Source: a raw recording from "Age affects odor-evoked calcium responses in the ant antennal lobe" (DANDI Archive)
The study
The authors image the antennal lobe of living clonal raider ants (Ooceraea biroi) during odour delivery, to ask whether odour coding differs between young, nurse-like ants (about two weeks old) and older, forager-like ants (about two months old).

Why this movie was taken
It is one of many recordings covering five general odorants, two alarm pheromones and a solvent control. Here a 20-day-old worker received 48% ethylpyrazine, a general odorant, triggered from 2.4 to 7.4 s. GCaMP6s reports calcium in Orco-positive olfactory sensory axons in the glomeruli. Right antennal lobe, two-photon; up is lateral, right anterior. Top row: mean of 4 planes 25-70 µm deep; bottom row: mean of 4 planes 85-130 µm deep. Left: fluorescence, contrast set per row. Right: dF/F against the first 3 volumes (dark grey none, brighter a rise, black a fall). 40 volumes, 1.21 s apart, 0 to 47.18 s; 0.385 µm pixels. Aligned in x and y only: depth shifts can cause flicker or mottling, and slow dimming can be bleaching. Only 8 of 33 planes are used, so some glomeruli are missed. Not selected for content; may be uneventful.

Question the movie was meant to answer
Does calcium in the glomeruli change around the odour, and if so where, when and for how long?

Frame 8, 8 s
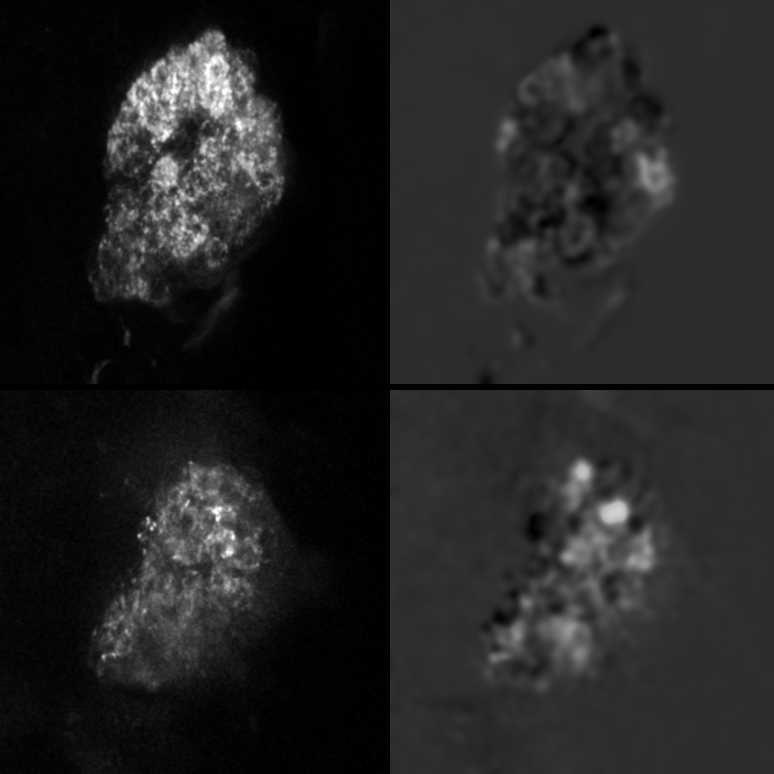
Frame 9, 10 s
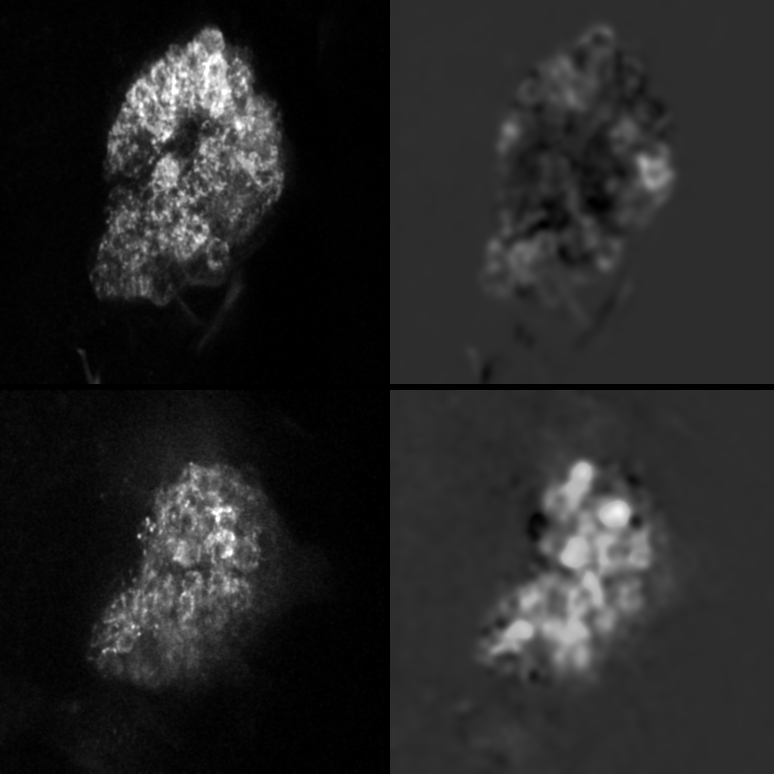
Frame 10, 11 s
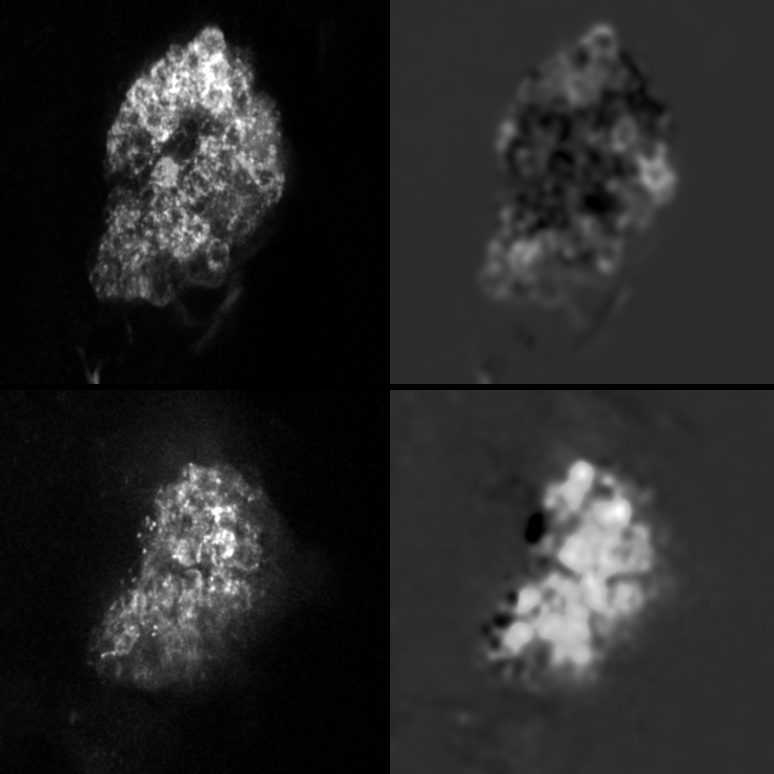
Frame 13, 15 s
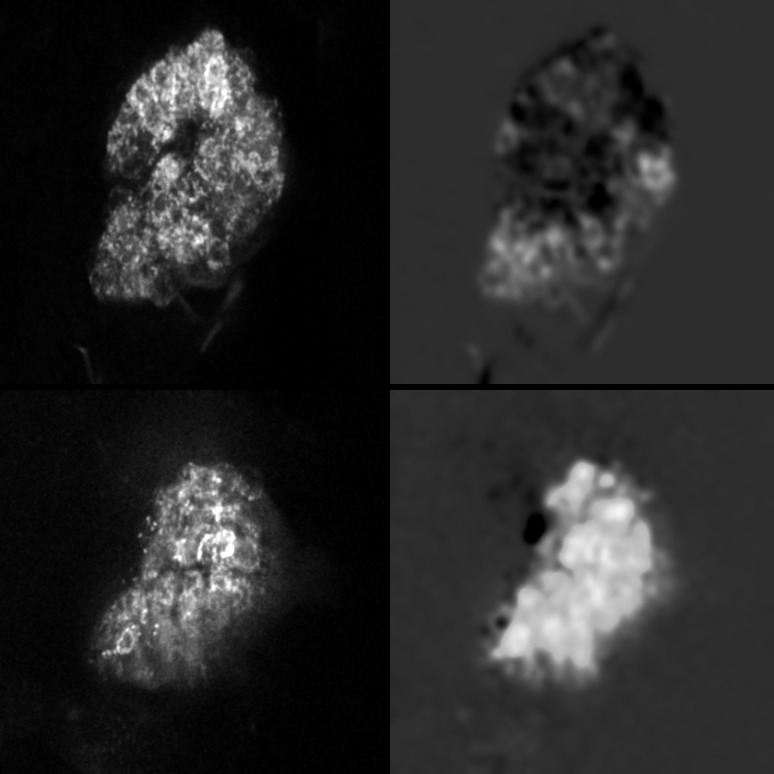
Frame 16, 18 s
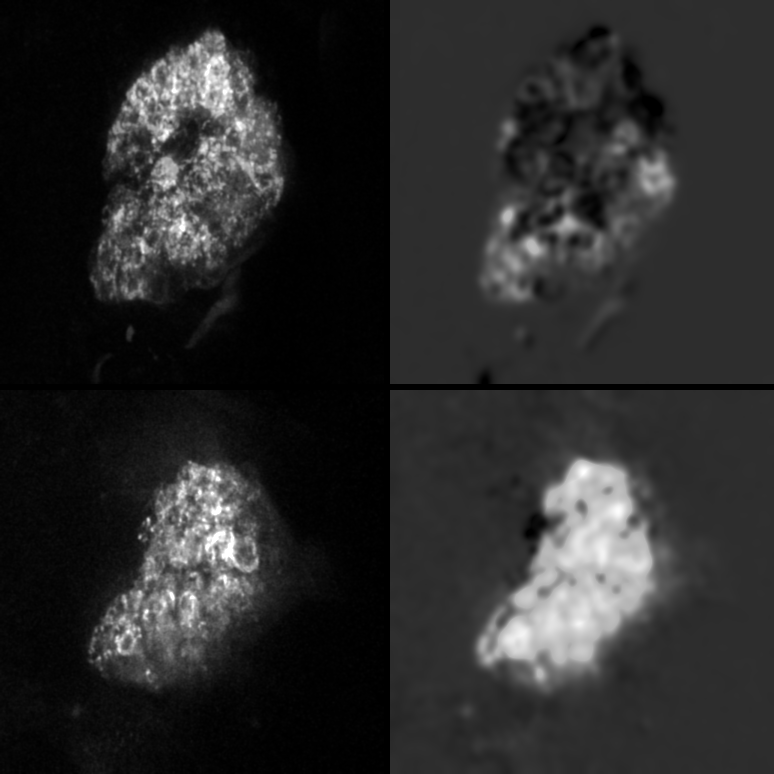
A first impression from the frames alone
A slow, nearly lobe-wide deep calcium rise grows mainly after the odour valve closes. Seen: up to 7 s only a few deep sites are raised. From 8 to 11 s the rise spreads over most of the deep lobe, about doubles the mean by 16-18 s, then decays over roughly 20-30 s, while most of the shallow lobe does not follow. Established: an odorant is expected to drive a limited set of receptor types, and GCaMP6s decays within seconds. Inference: this could be a second process beyond receptor-specific input, such as lingering high-dose odour recruiting weakly tuned neurons, shared depolarisation (for example extracellular potassium or loss of presynaptic inhibition), arousal or antennal movement. Upward drift of brighter tissue into the deep planes contributes and is the main rival, because new ring outlines appear at 12-18 s while shallow falls deepen. The notes' second-trial comparison (local sites without the broad rise) suggests a state-dependent event.

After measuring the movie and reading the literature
One odour trial lit the whole deep lobe
In one of four ethylpyrazine recordings, calcium slowly doubled across almost all of the imaged deep part of an ant's smell centre, a broad deep pattern that 3-hexanone also gave in both of its recordings.

Cause first: it is untested. Full three-dimensional registration, a calcium-insensitive channel, solvent trials, trial order and antennal video were not available.

What is seen is clear. In one ethylpyrazine movie the mean of the imaged deep lobe was flat to about 6 s, doubled by 16-19 s and returned to 1.11 at 47 s. At the peak, 170 of 190 deep sites were raised above 0.3. Most of the shallow lobe was not, except its posteromedial end. The first reader's description holds.

The event is 1 of 4 for ethylpyrazine. The same ant's other trial raised 5 of 198 sites in the peak window. A 16-day ant had at most 17 of 244. An 18-day ant had a partial rise, up to 47 of 128, spoiled by motion. Both 3-hexanone movies had broad deep rises with a mostly flat shallow row. The source paper already reports such breadth for 48% 3-hexanone and isopropanol in young ants. One of our broad 3-hexanone movies is from a 61-day ant, so I draw no age conclusion.

Could averaging or drift have made it? The rows are means of four planes, aligned only in x and y, and depth did change: fine structure altered between 6 and 11 s and stayed altered. But drift should lift sites where shallow tissue is relatively brightest. It did not: the correlation is -0.06, and 172 of 190 sites would need more than 10 um. Shallow structure stayed correlated at 0.76-0.92. Drift may add mottling and amplitude; it is a poor sole cause. Puncta were too unsteady to help, 0.58-1.73 of base. Using 8 of 33 planes means that 'lobe-wide' applies only to imaged depths.

The timing is less strange than it looked. The hot spot rose at 7.3 s and the rest at 9.7 s. After 3-hexanone the times were 4.8 and 7.3 s, the same lag. Late odour arrival may explain much of the delay, and the lag is no sign of an extra process here. The slow decay remains: half by 30 s against 16 s after 3-hexanone.

My reading, about 70%, is a genuine broad response of a known kind with a different odorant. Results against it: peak maps correlate only 0.44 with 3-hexanone, and the hot spot was alike in the broad and quiet trials, which does not suit a simple dose difference. Carry-over or mislabelling, about 18%, is not excluded, because the hot spot is shared with 3-hexanone and the anterior site is a soft marker. A separate network event, about 13%, rests on one movie.

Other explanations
1) Depth drift as the whole cause, about 5%. For: real structural change. Test: drift of brighter shallow tissue should raise sites most where the local shallow/deep ratio is steepest. The correlation is -0.06. With a locally exponential gradient, 172 of 190 sites would need more than 10 um of drift, and 32 rise more than the full shallow/deep ratio, which 60 um could not give. Shallow structure stays at 0.76-0.92. In the quiet trial of the same ant 8 of 198 sites pass the 10 um level. Limits: only two averaged depths are available. Puncta give no clean answer: 8 puncta ranged from 0.58 to 1.73 of base, alternating between frames. Drift may add mottling and part of the amplitude. 
2) Carry-over of another odorant, or a wrong label, about 18%. For: order was randomised and interleaved, the territory resembles 3-hexanone, and the deep hot spot is shared by 3-hexanone (4.7-fold), so it does not identify ethylpyrazine. Against: the shallow anterior site rises here and, by eye, in the two other ethylpyrazine ants, but not after 3-hexanone (0.94-0.97 to 21 s except one jump frame at 2.17). This site was chosen from the main movie, and it is weak in the quiet trial, so it is a soft marker. Isopropanol, not opened, is not excluded. 
3) Arousal or antennal movement, about 7%: untestable here. 
4) Display, saturation or bleaching: under 1%; raw fluorescence rises.

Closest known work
Nearest: PMC11265976 (opened). Same dataset and method; broad responses to 48% 3-hexanone and isopropanol in young ants, with gap-junction coupling and presynaptic modulation discussed. Left as new: one ethylpyrazine movie that is broad, slow to rise and decay, and not repeated in the same ant. 
PMC5960692 (passages opened): prolonged, odour-specific calcium after odour in fly sensory axons; not near lobe-wide. 
PMC3474990 (abstract opening only): honeybee patterns widen with concentration. 
PMC13733831 (abstract only): slow synchronous sensory-neuron calcium events in late raider-ant pupae; developmental, not odour-locked. 
PMC10334690, recalled as the group's earlier imaging paper, is not in the open collection and is unchecked.

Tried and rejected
Drift as sole cause: rejected on local-gradient and structure tests, within the limit of two averaged depths. The local-then-broad lag as evidence for a second process peculiar to this trial: rejected, same 2.4 s after 3-hexanone. The hot spot as an ethylpyrazine marker: rejected. Marginal puncta as a drift reference: inconclusive. Matching glomeruli between trials: unreliable, baseline deep structure 0.22-0.32. Brightness against structure after detrending: weak, -0.28, in the direction drift would allow. Literature searches found nothing closer.

